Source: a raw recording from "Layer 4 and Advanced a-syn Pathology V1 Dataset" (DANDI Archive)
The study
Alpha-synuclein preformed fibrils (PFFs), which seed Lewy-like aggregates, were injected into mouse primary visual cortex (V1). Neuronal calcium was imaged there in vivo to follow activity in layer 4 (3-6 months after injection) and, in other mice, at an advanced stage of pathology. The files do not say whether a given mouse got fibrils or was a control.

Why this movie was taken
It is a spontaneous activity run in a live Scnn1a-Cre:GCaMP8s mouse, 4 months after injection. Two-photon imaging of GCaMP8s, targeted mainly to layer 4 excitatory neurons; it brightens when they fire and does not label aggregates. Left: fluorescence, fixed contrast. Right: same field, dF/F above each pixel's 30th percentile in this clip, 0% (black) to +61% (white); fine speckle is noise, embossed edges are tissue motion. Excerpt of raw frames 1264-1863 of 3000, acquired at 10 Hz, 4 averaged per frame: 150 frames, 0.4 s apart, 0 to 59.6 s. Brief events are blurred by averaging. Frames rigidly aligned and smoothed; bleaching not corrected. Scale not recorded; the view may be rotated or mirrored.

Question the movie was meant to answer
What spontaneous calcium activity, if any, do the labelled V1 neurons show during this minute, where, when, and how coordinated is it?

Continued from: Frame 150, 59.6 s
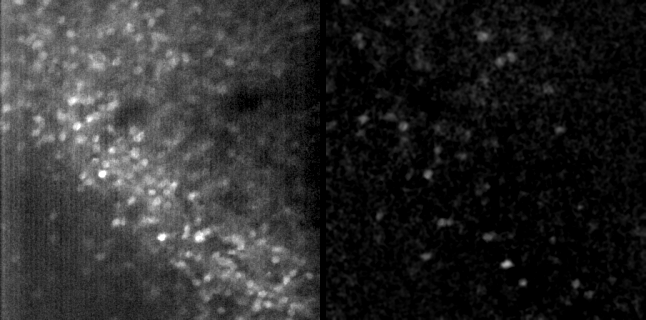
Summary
Layer 4 excitatory neurons in V1 normally combine thalamic input with local excitation under inhibitory restraint. Here, GCaMP8s reports their spiking as calcium rising and then being cleared. Over most of the minute about a tenth of the roughly 80 cells that ever became active were raised at once, and the set kept changing. Two wider recruitments stand out: more than twenty cells at 1.6-2.0 s and about 28 at 44.4 s, each built up over one to two seconds and accompanied by slight tissue movement. Between them near end, edge, mid-band and far end took turns, with quiet spells near 8, 11, 12.8 and 32 s. Some cells stayed raised for several seconds, probably through repeated spiking. Firing passed among edge neighbours at 57.2-58.0 s, then waned to weak, scattered signals by 59.6 s. Diffuse signal rose about 10% in labelled tissue every two seconds or so, and only about 4% where label is scarce. Its size followed tissue shift only weakly, so brief shared neuropil input is the likeliest main source, though focus changes are not excluded.

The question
Spontaneous activity is clearly present: single somata light up at 0.0 and 18.0 s, and several stay raised at 28.4 s against a dark background, where a field-wide change cannot explain them. It occurs along the band and in sparser cells beyond it throughout the minute. Coordination is weak. No burst recruits most somata, and cells a few soma widths apart are no more correlated than distant ones (mean correlation 0.00-0.05 in both); only touching pairs exceed this, and optical mixing may explain that. Timing does show a common influence: outside the two wide recruitments, somata began firing about twice as often during a diffuse rise and just after it as on average, even for rises with the least tissue shift. A second recording of the same mouse showed the same tendency at the peak of each rise. The widest recruitment, at 42.4-44.8 s, also suggests shared drive, but the view of silent cells changed then too, so a focus shift probably inflated the count. In other V1 work neuropil activity is coherent over at least 200 µm while cell-to-cell correlation is low (layer 2/3, PMC5519560), much like this. Motion and averaging limit the judgement. Nothing here shows an effect of alpha-synuclein.

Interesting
First, one of the touching pair at the band's edge is recruited repeatedly (18.0, 25.6, 38.0, 44.8 and 52.8 s), while its partner sometimes joins or leads (37.2 s) and sometimes stays silent (44.8 s and 52-57 s). They may share input but differ in excitability or inhibition. I am fairly sure of the recurrence, less of the mechanism, since optical mixing is possible. Faster imaging with signal unmixing, then paired recordings, would test it.

Second, two band neurons, the bright edge neuron and the lower-band neuron, rank in the brightest few percent of somata at rest, yet both are nearly silent at 18.0 s and respond strongly later (edge neuron at 18.8, 24.0, 44.8 and 52.4 s). They could express more sensor or hold higher resting calcium; the responses argue against inert cells. Confidence is moderate. A calcium-insensitive reference fluorophore or lifetime imaging would separate these.

Third, somatic firing tends to start with the diffuse rises. A common input could drive both, perhaps tied to arousal or movement, but axial movement of several microns can mimic activity in awake mice, most of all in small structures (PMC7318612). Confidence is moderate for shared input and low for its cause. Recording running and pupil size alongside a calcium-insensitive channel would distinguish them.

